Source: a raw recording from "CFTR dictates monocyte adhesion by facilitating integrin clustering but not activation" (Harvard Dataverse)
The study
The authors ask how CFTR, the protein mutated in cystic fibrosis, bears on monocyte adhesion and integrins. Flow-chamber recordings were made on three days, with or without the chemokine CCL2 and with 0, 10 or 50 µM CFTR inhibitor.

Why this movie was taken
It is one of many fields recorded to compare these conditions. This one has 50 µM inhibitor (compound and timing not recorded) and no CCL2 (inferred from the folder label). 'Adherence' names the assay, not what each cell does. The cells are monocytes of unrecorded source; other folders of the study use human blood monocytes. The paper describes a chamber coated with P-selectin and ICAM-1. Greyscale is transmitted light with DIC-like relief; nothing is fluorescent, so integrins cannot be seen. Dark bands at top and bottom appear to be channel walls. Flow runs right to left (inferred); shear stress and time since perfusion began are unknown. Single panel, 30 raw frames, 0.1 s apart (inferred), 0 to 2.9 s, about 0.97 µm per pixel (inferred), no registration. Cell density varies between fields, and so short a clip cannot show whether a cell stays put for long.

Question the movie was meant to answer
How do monocytes treated with CFTR inhibitor, without CCL2, behave on the coated surface under flow?

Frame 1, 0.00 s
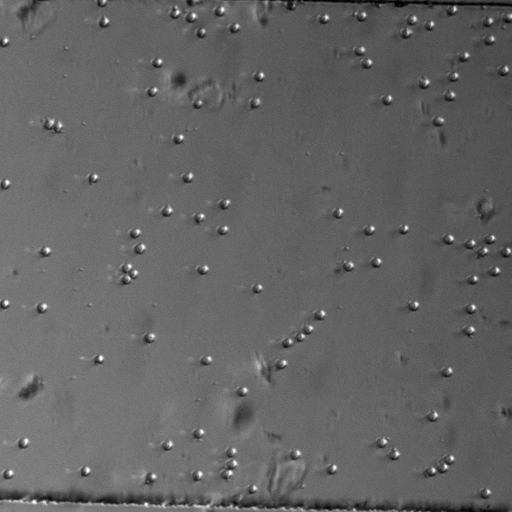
Monocytes are held, or are passing, on a surface built to imitate inflamed vessel wall. In such assays, PSGL-1 on the cell's microvilli forms brief bonds with P-selectin, slowing cells from the stream into rolling. The β2 integrins LFA-1 and Mac-1 can then bind ICAM-1, and firm arrest normally requires them to shift from a bent, low-affinity state to an extended, high-affinity one. A chemokine such as CCL2, acting through its receptor CCR2, can trigger that shift within seconds or less. Here CCL2 is apparently absent and the anion channel CFTR is inhibited, so the movie probes selectin capture and whatever integrin activity exists without the added chemokine.

At this moment several dozen monocytes lie scattered across the channel, compact and nearly spherical, with no obvious flattened edge or leading lamella. They have therefore not visibly spread, although a round cell may be rolling, newly arrested or moving freely near the wall. Most are single, but some form pairs, trios or an oblique row; held cells may have captured others or disturbed the flow so that neighbours landed nearby, or cells may have arrived already clumped. A single frame cannot separate these states, since adhesion must be judged from displacement under flow, and the inhibitor's effect needs untreated fields for comparison.

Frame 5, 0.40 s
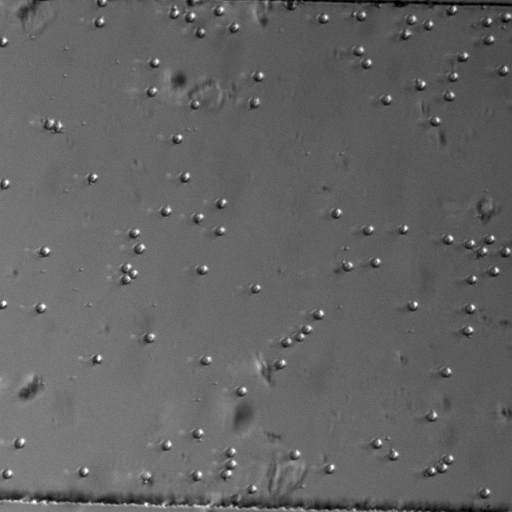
The monocytes are rolling rather than resting uniformly. Over 0.4 s nearly every cell creeps downstream by its own amount while surface debris stays put, so this is cell movement and not stage drift. The typical cell covers only about 0.8 µm (roughly 2 µm/s). A handful cover 3–5 µm, and the fastest, an irregular monocyte beside the lower wall, covers nearly 6 µm (about 14 µm/s). The tight trio hardly moves, and the touching pair and one isolated single do not move measurably. Free cells close to the wall would normally travel far faster, so even the quickest are probably braked by bonds.

P-selectin–PSGL-1 bonds probably break at each cell's trailing edge as new ones form ahead, and speed depends on how many hold at once. The stationary cells may have more such bonds, or some β2 integrin binding to ICAM-1 without added CCL2; 0.4 s cannot distinguish arrest from a pause. The small bleb on the irregular monocyte swings from its downstream side to its flank as it advances, consistent with turning. This spread of speeds cannot yet be attributed to CFTR inhibition.

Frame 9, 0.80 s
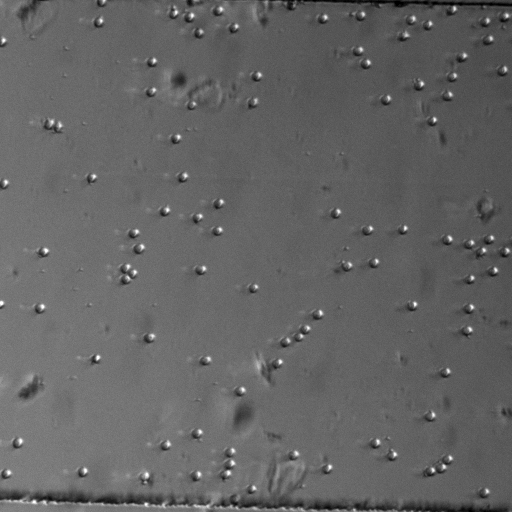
The monocytes keep rolling slowly, and individual cells are already changing pace. The typical cell again covers about 0.8 µm in 0.4 s (2 µm/s), and the quickest singles about 3 µm (8 µm/s). The irregular monocyte near the lower wall, the fastest at first, slows from about 14 to 5 µm/s, probably because it has gained bonds; its bleb now stays on the same flank, so it shows no further turning. No clear capture or release appears among the cells being followed, so bond formation and breakage are probably near balance over this interval.

The oblique row creeps about 1–1.5 µm downstream with its spacing nearly kept, whereas the trio barely shifts. Sitting close together therefore does not by itself mean arrest. The pair's roughly 0.8 s without displacement makes a very brief pause less likely, but many selectin bonds could hold it as well as β2 integrin–ICAM-1 bonds. The two can also act together: in neutrophils, P-selectin binding extends β2 integrins beside the ligated PSGL-1 within a second, and ICAM-1 then slows rolling (PMC9692129). Cells remain round, with no visible spreading.

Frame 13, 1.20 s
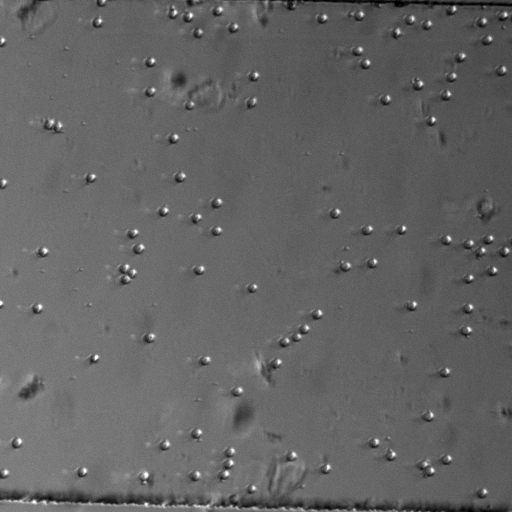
Rolling is interrupted by sudden slips, which shows how few bonds may restrain some monocytes. In the oblique group of three near the lower wall, the middle cell creeps until 1.0 s. By 1.1 s it has jumped about 16 µm, at least 160 µm/s, and is out of focus beside the leading cell. It probably swung up off the surface and passed around or partly over that neighbour, which does not move. Most of its surface bonds probably failed together. By 1.2 s it is back in focus at the group's downstream end and creeping, suggesting fast recapture by P-selectin, perhaps helped by contact with its neighbour.

A single near the upper wall slips between 0.8 and 0.9 s, about 7 µm downstream and 3 µm sideways, blurring as it goes, and is then held almost still. That is what one broken load-bearing tether could produce: in rolling neutrophils, tether breaks cause forward microjumps (PMC4928115). Most others keep rolling at about 1 µm per 0.4 s, while the touching pair has now held for 1.2 s. With no untreated field here, these slips cannot be credited to CFTR inhibition.

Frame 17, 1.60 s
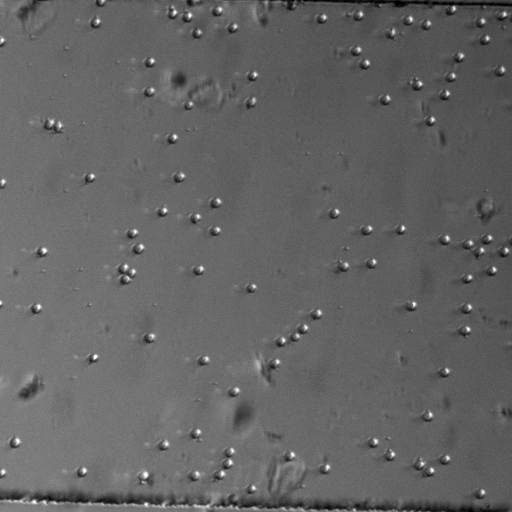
The monocytes return to gradual rolling, and neighbouring cells now draw apart, which suggests that each is restrained mainly by its own bonds to the surface. The leading cell of the oblique row advances about 3.5 µm in small steps while the three behind it creep 0.5–2 µm. Near the lower wall, the foremost cell of the group that slipped moves about 3 µm (8 µm/s), while the neighbour it passed stays in place. In another close trio there, the lowest cell moves about 4 µm and its neighbours 1 µm or less. These separations argue against firm clumps and show that the recaptured cell stays slow as it draws away from contact, probably on renewed P-selectin bonds.

The single that slipped near the upper wall hops again, about 3 µm between 1.5 and 1.6 s. It uncovers a small particle at the spot where its trailing side had been held. This may be membrane pulled off with a tether, or debris to which the cell was stuck. Most other cells advance about 1 µm. The touching pair has now held for 1.6 s and the tight trio barely creeps, so firm arrest remains possible for the pair but unproven, and no cell visibly spreads.

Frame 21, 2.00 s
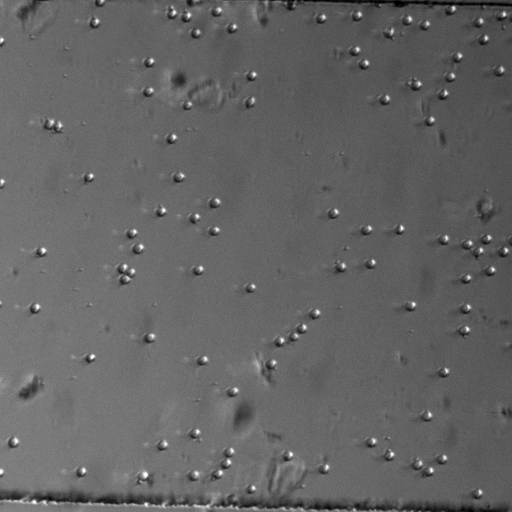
The monocytes go on rolling slowly, and individual cells prove able to change speed from one moment to the next, which fits a fluctuating number of load-bearing bonds better than fixed fast and slow classes. The front cell of the oblique row, which had just advanced about 3.5 µm, now moves only about 1.3 µm, in step with those behind it. The foremost cell of the group that slipped near the lower wall slows to about 2 µm (5 µm/s). Elsewhere the quickest cells cover about 3 µm in small steps, most cover about 1 µm, and no sudden slip occurs.

Two cells that had moved fast are now close to stopping. The irregular one by the lower wall moves about 0.3 µm in 0.4 s, and the single that hopped near the upper wall slows to less than 1 µm in the last 0.3 s. They may be gaining tethers or passing toward integrin-supported arrest. The touching pair and one isolated single have not moved measurably in 2.0 s and are the best candidates for arrest. Integrin–ICAM-1 binding without added CCL2 could explain them, but so could dense selectin bonds.

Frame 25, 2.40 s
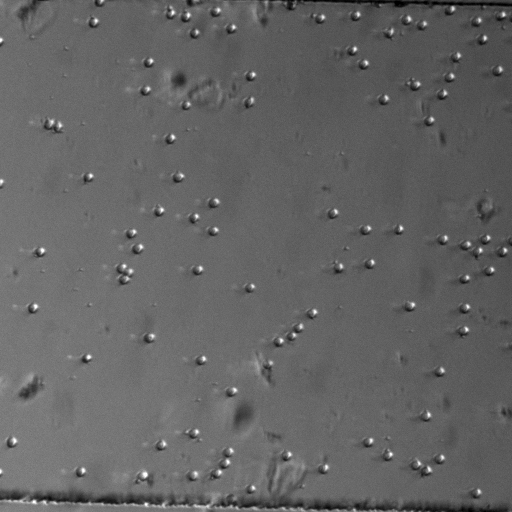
The monocytes keep rolling on individually changing bonds, and the oblique row now shows this in reverse. Its front cell, which earlier pulled ahead, moves only about 0.8 µm, while the three behind advance roughly 2–3.5 µm and begin to close the gap. Followers can therefore speed up without the leader doing so, as expected if each cell's bond number fluctuates independently, although flow disturbed by neighbours could contribute.

The fastest tracked single covers about 4 µm. It lies upstream in the lower part of the channel, barely moves for the first 0.2 s and then rolls at up to about 19 µm/s, probably after losing some, but not all, of its tethers. Most others advance about 1 µm. The tight trio is also loosening: its upstream member, almost still until 2.3 s, moves about 2 µm in the last 0.1 s, into the gap between its neighbours.

The touching pair has held for 2.4 s without measurable movement, as has one isolated single. Firm arrest is becoming a better explanation for these cells, but their round shape and the short clip still cannot separate integrin–ICAM-1 adhesion from dense selectin bonds.

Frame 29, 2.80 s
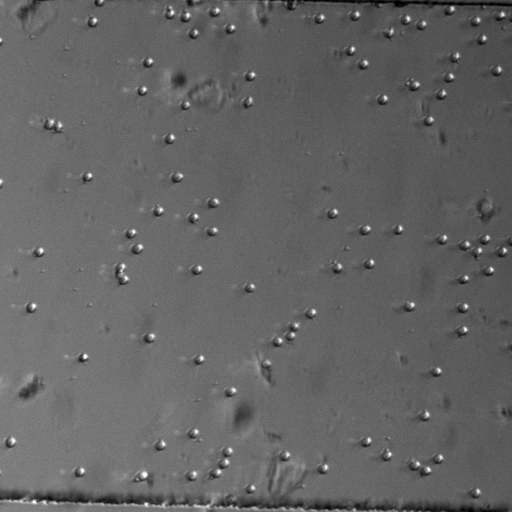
The monocytes continue to roll, and the tight trio gives way, so its earlier stillness was not firm arrest of all three cells. Its upstream member pushes between the other two, lines up with them by about 2.7 s, and emerges toward their downstream side by 2.8 s. It covers roughly 8 µm at a fairly steady 20 µm/s while its neighbours shift 1 µm or less. Its outline blurs into theirs as it passes, so it may be climbing partly over them. It probably lost most of its surface bonds. Contact with its neighbours, perhaps through L-selectin–PSGL-1 bonds, may have kept it far slower than the cell that slipped earlier.

In the oblique row, the third cell rolls about 4.5 µm and comes to within about 3 µm of drawing level with the one ahead. Most cells advance about 1 µm, a few 3–3.5 µm. The touching pair has now held for 2.8 s, and its holding bonds remain unidentified. No cell visibly spreads, and without an untreated field this behaviour cannot be credited to CFTR inhibition.

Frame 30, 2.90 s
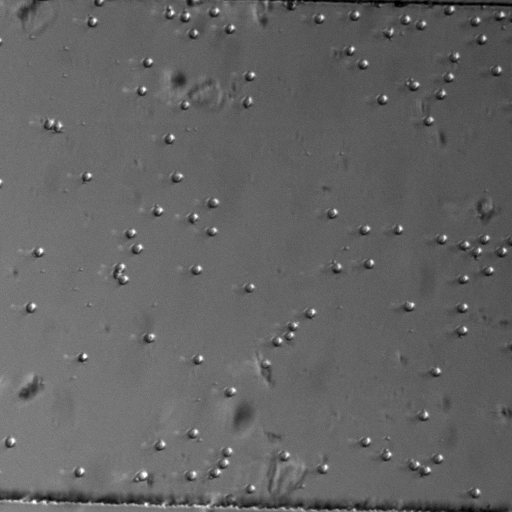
The passing monocyte in the former tight trio keeps working its way out between its neighbours, advancing about 2 µm in 0.1 s while they shift by 0.3 µm or less. It therefore has neither been recaptured firmly nor swept away. A few remaining surface bonds, or contact with the adjacent cells, probably still brake it. Most other monocytes move about 0.2 µm and none more than about 1 µm, consistent with continued slow rolling, and I see no new slip, capture or release.

The touching pair and one isolated single have now held for the full 2.9 s, moving less than 0.1 µm, whereas almost every other cell has rolled 2 µm or more. Across the clip, these inhibitor-treated monocytes mostly roll slowly and irregularly, slip occasionally, and include these few stationary cells, without visible spreading. Selectin-supported rolling therefore probably persists, while some integrin–ICAM-1 adhesion without added CCL2 remains possible. Whether CFTR inhibition altered rolling speed or arrest cannot be judged from this field alone and needs longer tracking.

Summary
In this assay, P-selectin should hold monocytes through short-lived PSGL-1 bonds that form ahead and break behind, producing rolling; activated β2 integrins can then bind ICAM-1 and stop the cell. From 0 to 2.9 s, most of about 90 monocytes crept downstream at roughly 1–4 µm/s (median 2.5), far slower than free cells near the wall would normally travel. Individual cells sped up and slowed, as expected if the number of load-bearing bonds fluctuates.

Sustained rolling was broken by slips. Between 0.8 and 0.9 s a single near the upper wall jumped about 7 µm. Between 1.0 and 1.1 s, the middle cell of a group near the lower wall jumped about 16 µm (at least 160 µm/s), rising out of focus past its unmoved neighbour, then crept again. From 2.3 s, one member of the tight trio squeezed between its neighbours at about 20 µm/s. Neighbours in the oblique row drew apart and closed up independently, so each was probably held mainly by its own surface bonds. A touching pair and one isolated single moved less than 0.1 µm throughout, and no cell visibly spread.

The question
Without CCL2, monocytes treated with 50 µM inhibitor mostly rolled slowly and irregularly, with occasional slips and a small stationary minority. Comparing 0.00 with 2.90 s shows this mixture; 0.80, 1.60 and 2.40 s show that rolling is sustained, and the rearranged group at 1.60 s records the earlier slip.

The movie answers the descriptive question partly. Selectin-type rolling evidently persists, but 2.9 s cannot establish firm arrest, and stationary cells could be held by integrins or by many selectin bonds. Other fields from the same day give some context. Two untreated fields without CCL2 also roll, at a median of 2.0–2.1 µm/s, and a second 50 µM field at 2.3 µm/s, so no large effect on rolling is evident. In a field with CCL2 and 10 µM inhibitor nearly all cells stay in place. The untreated fields are about three times more crowded and the shear is unknown, so small differences mean little. Whether 50 µM inhibitor changes CCL2-driven arrest needs fields with both, and longer tracking.

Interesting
First, two cells nearly stopped after moving fast. The irregular one by the lower wall fell steadily from about 14 µm/s to less than 1 µm/s by 2.0 s, and the single that slipped near the upper wall was almost still after 1.8 s. They may have gained selectin bonds or partial integrin engagement; P-selectin alone can extend nearby β2 integrins within a second in neutrophils (PMC9692129). The slowing is clear, the cause is not. The field as a whole did not slow, since other cells accelerated. Tracking with β2- or ICAM-1-blocking antibodies would test it.

Second, both clear rearrangements within groups involved close neighbours. Contact may help recapture or brake a slipping cell, perhaps through L-selectin–PSGL-1; disturbed flow is an alternative. Confidence is low with two events, and the upper-wall single was held again without a touching neighbour. Compare slips in isolated and grouped cells, with and without L-selectin blockade.

Third, the touching pair and one isolated single stayed still while almost every other cell rolled 2 µm or more, so they look like a distinct state rather than the slow end of rolling. They may be a subset with active integrins, may sit on dense P-selectin, or may be stuck nonspecifically. Their stillness is clear, its cause unknown. Raising shear, adding EDTA or blocking antibodies, and staining for extended β2 integrin and monocyte subset would help.

